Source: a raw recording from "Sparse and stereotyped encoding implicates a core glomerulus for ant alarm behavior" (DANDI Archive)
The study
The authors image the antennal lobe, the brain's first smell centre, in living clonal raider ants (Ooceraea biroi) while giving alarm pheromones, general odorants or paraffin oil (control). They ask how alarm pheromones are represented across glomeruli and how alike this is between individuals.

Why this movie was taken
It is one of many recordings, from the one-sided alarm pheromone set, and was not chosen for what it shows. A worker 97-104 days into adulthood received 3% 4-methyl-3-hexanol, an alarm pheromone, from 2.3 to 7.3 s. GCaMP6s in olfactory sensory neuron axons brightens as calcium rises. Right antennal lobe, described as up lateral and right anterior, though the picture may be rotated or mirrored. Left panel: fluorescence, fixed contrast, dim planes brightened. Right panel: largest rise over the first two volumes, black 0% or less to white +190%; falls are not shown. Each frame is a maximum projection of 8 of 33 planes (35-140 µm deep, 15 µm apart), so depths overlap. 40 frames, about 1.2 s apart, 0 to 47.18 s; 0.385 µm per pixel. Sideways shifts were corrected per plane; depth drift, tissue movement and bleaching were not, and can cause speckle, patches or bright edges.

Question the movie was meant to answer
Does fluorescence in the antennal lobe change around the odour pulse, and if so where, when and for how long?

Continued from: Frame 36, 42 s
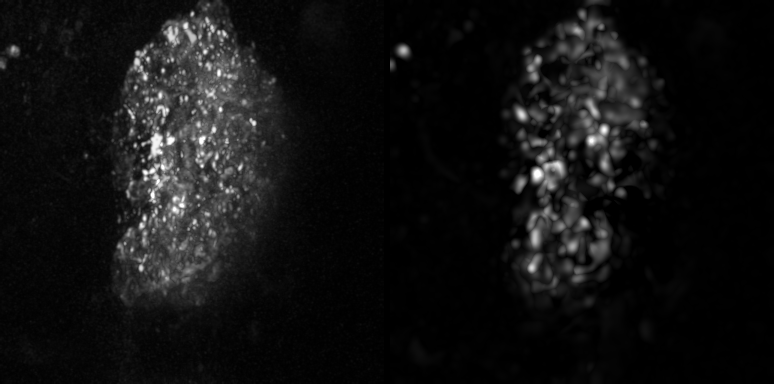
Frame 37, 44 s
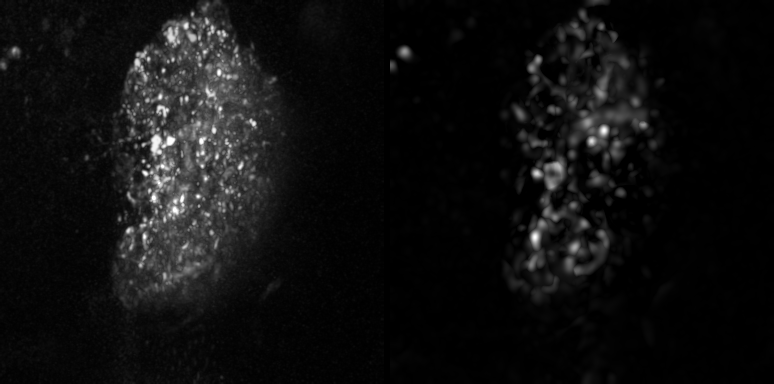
The sensory axons of the anterolateral patch now show little distinguishable pheromone response, about 36 s after the pulse ended: the haze thins to faint streaks without regaining its ring. The anterior crescent is gone as well, leaving its dark core unoutlined. Calcium has probably returned close to rest, but the fall coincides with another tissue shift, so this volume cannot time the end of recovery.

Rises across much of the lobe weaken together within one volume, while the medial curved band persists but thins, beaded axons reappear beside the posterior edge and a strand shows beyond the medial one. Displacement in depth explains this better than many glomeruli recovering at once.

The smooth band just medial to the patch stands out again and reaches further into the lobe as the patch fades. A continuous stretch spanning several glomerulus widths suggests displaced neuropil more than late input to one glomerulus. The central patch becomes an evener ring, its neighbour dims, and the two spots medial to the main patch persist, all still without a clear link to the odour.

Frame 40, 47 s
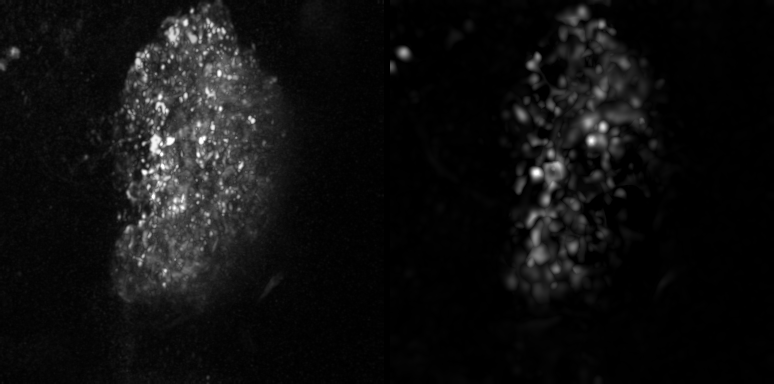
The sensory axons of the anterolateral patch show no renewed pheromone response almost 40 s after the pulse ended. Only a faint, ringless haze remains, so terminal calcium is probably near rest, with any residue inseparable from displaced neuropil. The anterior crescent has not returned either.

Tissue movement explains the other changes. At 45 s the central patch nearly disappears and its neighbour dims while the medial curved band breaks up; all return at 46 s, together and in their old shapes. By 47 s scattered rises replace the band as the medial neuropil changes texture and a strand beyond the anteromedial edge sharpens. The two spots by the smooth band swap relative brightness, while the band itself persists, too late and too extended to suggest input to one glomerulus.

Overall, this recording supports one strong local input, clear from about 7 s, peaking near 10 s and waning over some 30 s, and a second, weaker anterior one from about 8 s. Movement makes their ends uncertain and could hide weaker responses. One trial cannot tie them to this odour, but a second trial of the same odour in this ant lights the same two places at the same time, and two other ants given it show a matching strong patch with a weaker anterior one.

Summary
Odorant receptor neurons in the antenna send axons to the antennal lobe, where axons sharing a receptor generally converge on one glomerulus. GCaMP6s reports calcium in these axon terminals, so the movie shows input rather than projection neuron output. Before the pulse the axons showed only scattered fluctuations, including a rounded central patch. Through 6 s, during the pulse (2.3-7.3 s), no rise held its place convincingly. One compact anterolateral patch, in the stated orientation and about 14 µm across, then rose clearly at 7 s, strengthened at 8 s and peaked near 10 s. It dimmed by 11-16 s, partly rebounded at 17-19 s, and declined as a rim around a dimmer core, losing its ring by 40-41 s. By 44-47 s only haze remained, probably with calcium near rest. A weaker anterior patch rose at about 8 s, became a ring, then a crescent around a fixed dark core, and faded by 40-44 s. Elsewhere, medial outlines and lobe-wide rises repeatedly came and went, mostly as tissue shifted in depth. The central patch and its neighbour often brightened, without a clear link to odour.

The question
Yes, in at least one place. Fluorescence rises most convincingly in one anterolateral patch, probably one glomerulus or a few neighbours. The rise is absent through 6 s, clear at 7-8 s, strongest near 10 s (about 150% on average, more in the core), near half its peak at 25 s and reduced to haze at 47 s. Its fixed place favours calcium over movement, as does its survival at 15 s, when the tissue came back near its starting depth. The anterior patch is a probable second, weaker response. Onset came about 5 s after the stated start of the pulse, and the end is uncertain, between roughly 30 and 44 s. Movement could hide weaker input or mimic some of it.

Other recordings strengthen the odour link. A second trial of this odour in the same ant and trials in two other ants show a matching strong patch starting in the same volume, with a weaker anterior patch. In this same ant, 48% 4-methyl-3-heptanol gave no comparable anterolateral patch, although the anterior place rose. No paraffin oil trial was compared, so an effect of the air stream itself is unlikely but not formally excluded.

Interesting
1. The anterolateral input rises late and outlasts the pulse by over 20 s. The same lag and a similar slow fall recur in the second trial and in two other ants, so they are not a quirk of this recording. I am fairly sure of the time course. Part of the lag is probably delivery: a related study reports a 3 s delay in redirecting odour air and used the first five volumes as baseline (PMC11265976). Lingering odour or prolonged receptor neuron firing could cause the slow fall. Measuring odour at the antenna while recording antennal spikes, with different pulse lengths and oil controls, would separate these.

2. The patch is filled at 10-11 s but has a bright rim and dim core by 19-24 s. Terminals in a glomerulus's outer layer might stay active longer, but two other ants keep a core at least as bright as the rim, so a changed depth in this ant is likelier. My confidence is moderate. Fast imaging of that glomerulus beside a calcium-independent marker would tell.

3. The tissue moves back and forth: it nears its starting appearance at 15 s and takes up similar positions at 31 and 35 s. Muscles or haemolymph pumping might drive this, and an alarm pheromone might change it, although movement began before the pulse. I am fairly sure of the movement, but unsure of its source. Filming antennae and mouthparts during odour and oil trials, while tracking depth, would test this.

